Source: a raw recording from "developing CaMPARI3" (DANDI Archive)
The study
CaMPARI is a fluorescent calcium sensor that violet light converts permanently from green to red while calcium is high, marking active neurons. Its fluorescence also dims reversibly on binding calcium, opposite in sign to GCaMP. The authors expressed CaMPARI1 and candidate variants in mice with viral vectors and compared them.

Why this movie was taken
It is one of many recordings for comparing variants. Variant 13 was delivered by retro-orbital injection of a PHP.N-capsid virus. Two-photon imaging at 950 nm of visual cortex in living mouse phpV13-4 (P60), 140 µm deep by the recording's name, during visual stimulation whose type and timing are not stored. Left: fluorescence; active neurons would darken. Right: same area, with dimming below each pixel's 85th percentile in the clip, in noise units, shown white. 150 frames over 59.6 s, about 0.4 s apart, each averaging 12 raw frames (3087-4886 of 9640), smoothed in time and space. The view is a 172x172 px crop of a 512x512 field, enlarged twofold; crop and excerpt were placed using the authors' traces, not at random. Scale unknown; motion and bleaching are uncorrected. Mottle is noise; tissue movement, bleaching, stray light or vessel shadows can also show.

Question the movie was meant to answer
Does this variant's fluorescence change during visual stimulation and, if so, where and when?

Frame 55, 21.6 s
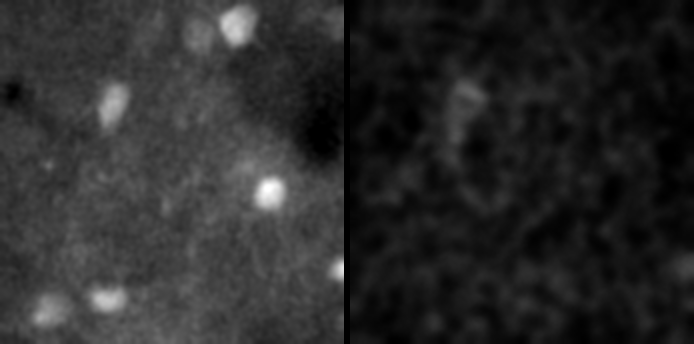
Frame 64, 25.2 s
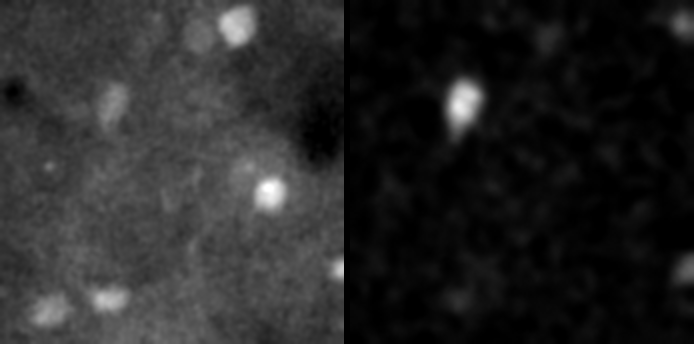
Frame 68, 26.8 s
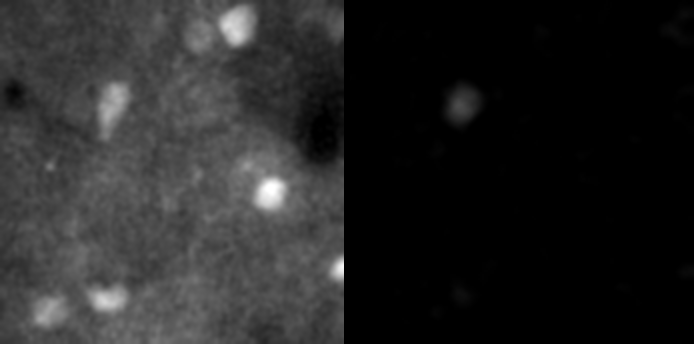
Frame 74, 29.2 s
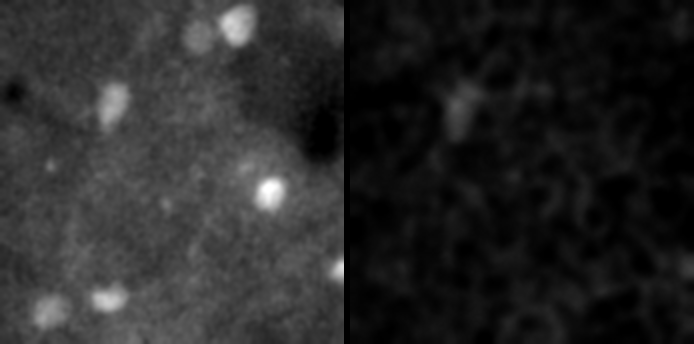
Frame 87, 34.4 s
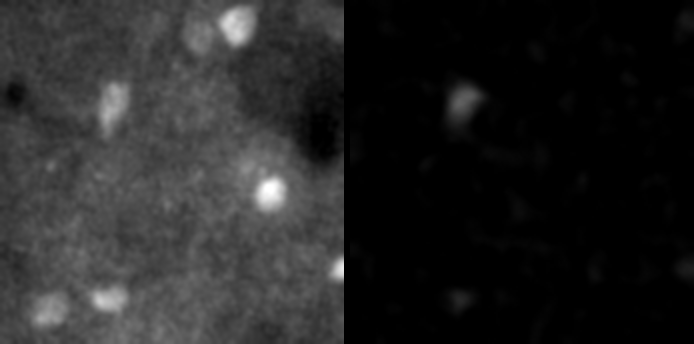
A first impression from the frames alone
Two neuron groups take turns across the 8 s cycles, with a hint of a four-cycle repeat. Seen: the elongated and right-margin cells dim strongly together in the cycles starting near 21, 29 and 53 s, and only weakly near 5, 13, 37 and 45 s. The lower right-hand cell dims most near 7, 16 and 46 s. The event under way at 0 s falls four cycles before the 32 s event. Established: V1 cells are often orientation tuned, and directions four steps apart in an ordered eight-direction series share an orientation. Inference: the alternation looks like tuning to an ordered stimulus set. This would mean the variant resolves stimulus preference from reversible dimming alone, without photoconversion. The clip holds barely two repeats, so chance or brain state remains possible.

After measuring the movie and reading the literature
Some neurons dim every fourth stimulus cycle
In a living mouse's visual cortex, four of nine bright cells carrying a sensor that darkens with activity dimmed together most strongly in cycles four steps apart, as expected if they prefer one grating orientation, while a neighbour dimmed in every cycle.

What cannot be tested comes first: the stimulus log and the full recording are not available, and the excerpt holds one block of eight cycles. Orientation tuning is therefore an inference.

The movie shows bright cells in mouse visual cortex, some darkening on an 8 s beat, which is real (neuropil autocorrelation). Four of nine cells, led by the elongated soma and including the right-margin cell, dim together. The elongated soma falls 25, 17 and 18% in the cycles near 21, 29 and 53 s, against 4-5% in its surround. Near 5 and 37 s it does no more than its surround; near 13 and 45 s it falls about 10%, which is not weak. The lower right-hand cell dims in all seven measured cycles and is uncorrelated with that group (r 0.11). The groups do not take turns: one is selective, one cell is broad.

The four-cycle repeat passes a shuffle test in this clip: elongated soma 0.73 at four cycles and -0.85 at two; joint p 0.018. Over all nine cells the amplitude-weighted p is 0.04-0.05, depending on the window. The pattern fits opposite directions alike and orthogonal ones unlike.

Supporting evidence is that dimming begins at the same phase from the first raw frame in both recordings of this mouse; that V10-4 shows a nearly uniform brightening, like monitor light, in that half-period; and that a published protocol of eight directions, 4 s on and 4 s gray, five times makes 9600 frames, against 9640 here. In the sister movie one cell prefers positions 2 and 6, another 3 and 7. Combined over both movies, p is 0.0012.

Against it: only 2 of 13 sister-movie cells show it, and without the strongest cell that movie gives r 0.14, p 0.21. Dropping the pair with the deepest dip leaves p 0.14 in both movies. Three movies from other mice, with little locking, give none of 12 cells.

Could processing have made it? Smoothing over 0.4 s and a fixed 85th-percentile baseline cannot create a repeat at 32 s. Choosing the excerpt for its clearest dip inflates dip size and, as the leave-out test shows, part of the significance rests on that dip. Display conversion and drift are excluded; brain state is not fully excluded (0.15).

PMC9871923, the nearest paper opened, already reports oriented V1 cells from reversible CaMPARI dimming. Only variant 13 and its systemic delivery remain as new; no CaMPARI3 paper was found.

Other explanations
(1) Brain state or gain that chanced to be high in those cycles, about 0.15. For: four cells covary, neuropil is deeper in the same cycles (-3.6 to -4.7 vs -0.9 to -2.3%), one block only. Against: lower-right cell does not follow; two sister-movie cells prefer different four-apart pairs; simulated slow noise gives r above 0.7 in 1.9% of runs.
(2) Another ordered set repeating every four items (static orientations, positions): a variant of the main reading, not separable without logs.
(3) Neuropil, out-of-focus light or haemodynamics, under 0.05 for the large dips (surround 2-5% vs 16-25%). It does account for the elongated soma's dips near 5 and 37 s.
(4) Motion, focus, bleaching, under 0.02: elongated trace vs shift |r| at most 0.07; the bright right-hand cell varies by 1.1%.

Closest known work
Nearest: PMC9871923 (opened). CaMPARI1 vs CaMPARI2 in mouse V1; classifies 'oriented' cells from reversible green dimming (8.6% of CaMPARI1 cells), Figure 4A caption says traces from such cells are plotted. Same: readout, kind of result, apparently protocol. Differs: not variant 13 or PHP.N delivery; five repeats with statistics. Left as new: only the variant and delivery.
PMC6202339 (passages opened): direction responses and orientation selectivity index in V1 with CaMPARI2 photoconversion; not these variants.
PMC10570384 (passages opened): 8 directions, 4 s gratings; 8 s gray for photoconversion, 4 s gray for jGCaMP7s.
PMC4338011 (abstract opening only): anaesthesia spares orientation but reduces direction selectivity in V1; anaesthesia is not recorded here.

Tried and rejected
Whole dimming-map correlations by lag: lag 4 highest but weak (main 0.36 vs 0.29, 0.17, 0.26 at lags 1-3; sister 0.18 vs 0.20 at lag 1), so no support from the sister. Leaving out the deepest pair: no longer significant in either movie. Leaving out the deepest cell: main survives (0.61, p 0.03), sister does not. V14-3 and V8-4: amplitude-weighted r -0.35, -0.88, -0.21; 8 s locking is weak there, so they are poor controls and also no support. Positive control: a synthetic tuned cell with noise is recovered in 63% of runs, so misses are expected. Treating the four main cells as independent: rejected. All-frame folding and stimulus logs: not available.

